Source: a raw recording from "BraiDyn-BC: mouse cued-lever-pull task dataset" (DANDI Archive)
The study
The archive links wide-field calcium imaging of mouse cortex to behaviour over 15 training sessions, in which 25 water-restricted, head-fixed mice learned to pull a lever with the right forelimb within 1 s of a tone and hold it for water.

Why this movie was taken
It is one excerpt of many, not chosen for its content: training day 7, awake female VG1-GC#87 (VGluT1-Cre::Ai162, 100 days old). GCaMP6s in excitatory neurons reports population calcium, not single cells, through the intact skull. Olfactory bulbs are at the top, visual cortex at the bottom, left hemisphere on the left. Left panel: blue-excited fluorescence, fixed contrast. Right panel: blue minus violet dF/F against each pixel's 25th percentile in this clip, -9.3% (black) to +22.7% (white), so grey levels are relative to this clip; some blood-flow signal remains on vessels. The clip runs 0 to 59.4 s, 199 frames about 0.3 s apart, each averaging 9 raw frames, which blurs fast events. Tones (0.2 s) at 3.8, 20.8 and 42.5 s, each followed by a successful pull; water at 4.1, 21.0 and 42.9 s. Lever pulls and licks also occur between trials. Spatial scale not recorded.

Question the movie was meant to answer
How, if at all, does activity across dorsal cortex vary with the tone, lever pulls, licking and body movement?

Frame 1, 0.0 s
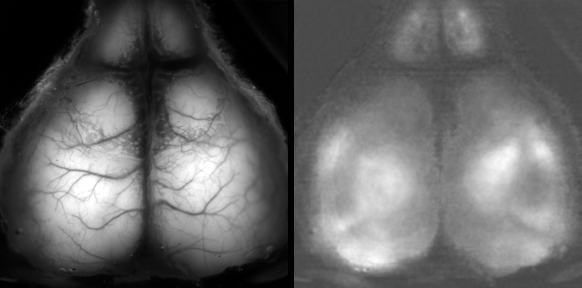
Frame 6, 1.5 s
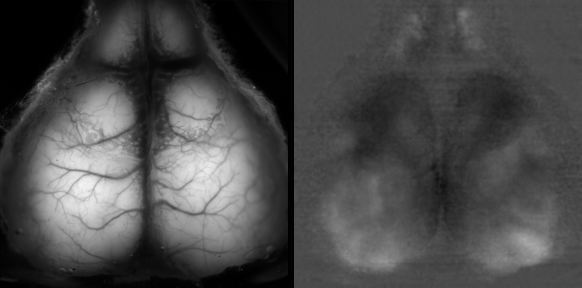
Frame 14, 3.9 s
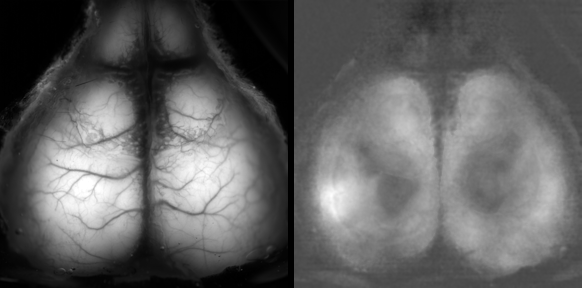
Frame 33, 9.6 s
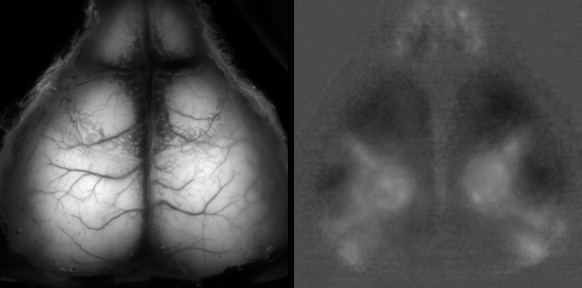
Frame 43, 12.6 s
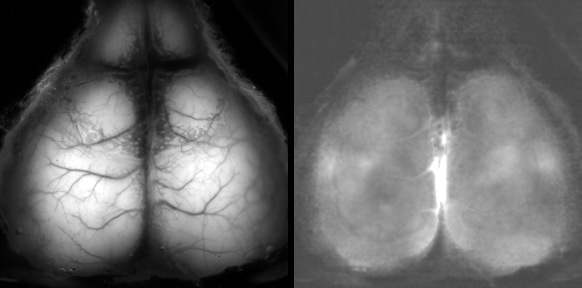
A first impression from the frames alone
Cortex may follow a clock that starts at lever release, and tones may come only after the mouse has withheld pulling. From the pull times in the notes, the three tones come about 3.4, 3.8 and 3.7 s after the last lever movement began or ended. No uncued gap between pulls exceeds about 3.1 s. That is what a rule giving the tone only after a no-pull period would produce, though the background states no such rule. The frames fit an order after release: a trough at about 1-2 s (29.4, 40.5, 54.3, 59.4 s), then frontal-on, central-off at about 2-3 s (3.3, 20.1, 35.4, 54.6 s). The frontal state could then represent waiting, withholding or elapsed time rather than preparation of the next pull. The uncued pulls at 35.9 and 55.5 s, both about 3.1 s after release, could be premature responses timed to an expected tone. This is inference from few gaps, and if true it explains why this state precedes every tone.

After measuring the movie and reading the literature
Tone waits for stillness; no cortical clock shown
In six clips all 39 tones that could be checked came at least 3.3 s after the mouse last let go of the lever, as the paper's rule requires, but the brain activity in those pauses was predicted no better by time since letting go than by time to the next pull, so a cortical clock is not shown.

Said first: the test that would decide the clock, movement-matched gaps across whole sessions, cannot be run here, and the alignment test that could be run went against it. Over five movies, release predicts the frontal-minus-central signal better than the next pull in 17 of 34 gaps, which is chance.

The timing half of the finding is right and ordinary. All 39 tones with an earlier release in view come at least 3.3 s after it, and the paper states the rule: a random 3-4 s interval, extended if the mouse pulls.

The sequence is in the pixels of this clip. After release central cortex dims, and frontal exceeds central 2-3 s later in 6 of 6 long gaps. The uncorrected blue panel shows the same (r 0.90-0.96), so the correction did not create it, though blood flow is not excluded. The two regions are uncorrelated overall here and positively correlated in four other movies, so this is not a general opposition.

What drives it is inferred. Central signal follows body movement here (rho 0.85) and in three other mice, but not in two later sessions of this mouse. A fall after movement stops is locked to release without any timer. The time of the largest frontal rise, searched to 0.3 s before the pull, shifts with the pull when five movies are pooled (slope 0.94 against a null of 0.49, fraction 0.014), and scatters 0.62 s to the pull against 0.98 s from release. Pooling mixes mice with different delays, so this could partly reflect differences between mice.

Evidence for the clock remains in this clip. Release alignment gives the higher score for frontal (0.40 against 0.12), in 6 of 6 gaps after the first 1.5 s is dropped, and the first frontal step scatters 0.49 s from release and 0.63 s to the pull. Movie 2 shows the same for the first step, and movie 5 for frontal-minus-central. But six gaps spanning 2.6-4.0 s cannot separate the accounts, and the same mouse three days later shows no predictable alignment. Uncued pulls do not bunch before the minimum delay.

A waiting or expectation state is possible. Frontal-minus-central is high before tones here and in 3 of 5 other movies, but in those three because central is low, and every tone follows stillness by design.

I favour stillness followed by frontal activity related to the coming pull or tone (about 70%); a release clock about 10%. The nearest paper I opened, PMC9671502, used a 3 s lever lockout, saw a pre-pull negative phase, and warned that recent repeated pulls shape the signal. What is left is a cued example of that kind.

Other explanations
Clock from release, about 10% (each mouse's own clock included). For: main and movie 2 first-step scatter; main frontal 6 of 6 gaps after 1.5 s; movie 5 D 0.51/0.19 (8 of 9 gaps after 1.5 s). Against: 17 of 34 gaps overall, same mouse day 10 unpredictable, pooled slope near 1. Day 14: four frontal peaks in 22.5-47.5 s with no pull in view, two near tones. Release alignment is also favoured by post-movement decay.
Withholding or temporal expectation, about 15%. For: D high before tones in main and 3 of 5 others; frontal high before tones in main, day 10 and day 14 (0.026, 0.011, 0.000). Against: frontal alone not high before tones in movies 2, 3, 5; every tone follows stillness by rule, so the two cannot be separated here.
Artefact, about 5%. The uncorrected blue panel gives the same traces (r with corrected: frontal 0.94, central 0.90, D 0.96), so the violet subtraction did not make the pattern. Blood flow is not excluded by that; the midline sinus flash at pulls is probably vascular. Nine-frame averaging limits timing to 0.3 s, the 59 s excerpt gives only six usable gaps, the percentile baseline makes dark mean below this clip's 25th percentile, and the wide-field signal pools depths.

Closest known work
Nearest: PMC9671502 (passages opened). Same: wide-field calcium in mice pulling a lever with a 3 s no-pull lockout; inter-pull intervals peak at 3 s in four of six mice; negative phase in cortex before pulls; authors attribute oscillations to repeated recent pulls and discuss withholding and counting. Differs: no cue, aligned to pull. Left as new: only the frontal-up, central-down pattern in a cued version, in 6 of 6 gaps of one clip.
PMC8285666 (passages opened): orofacial suppression with frontal activation while licking is withheld; whisker-cued.
PMC8186564 (passages opened): expectation modulates motor cortex responses to visual evidence.
PMC12851927 (search abstract only): frontal ramping as adjustable timer. PMC12005370 (search abstract only): motor cortex and striatum during waiting in rats.
PMC12307678: source, passages opened.

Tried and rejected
Tests the clock needs: (a) release against pull alignment over varied gaps: run, 17 of 34 for D, against the clock; (b) rise time against gap length with a random-time null: run, against it pooled, undecided in main; (c) same mouse, other days: run, day 10 against, day 14 not testable; (d) movement-matched gaps and whole sessions with raw 30 Hz data: cannot be run here; (e) premature pulls near the minimum delay growing with training: not testable; main shows none, movie 5 has 3.3-4.3 s but also 2.4-2.5 s.
Rejected as proof: release alignment with gaps of at least 1.2 s (D 0.78/0.02), because decay after movement favours release; pre-tone means, because of the task rule. A pooled run crashed and was redone.
First frontal step pooled: slope 1.04 +/- 0.21, scatter 1.12 s from release, 0.81 to pull, n=29 of 34 gaps; same between-mouse caveat.

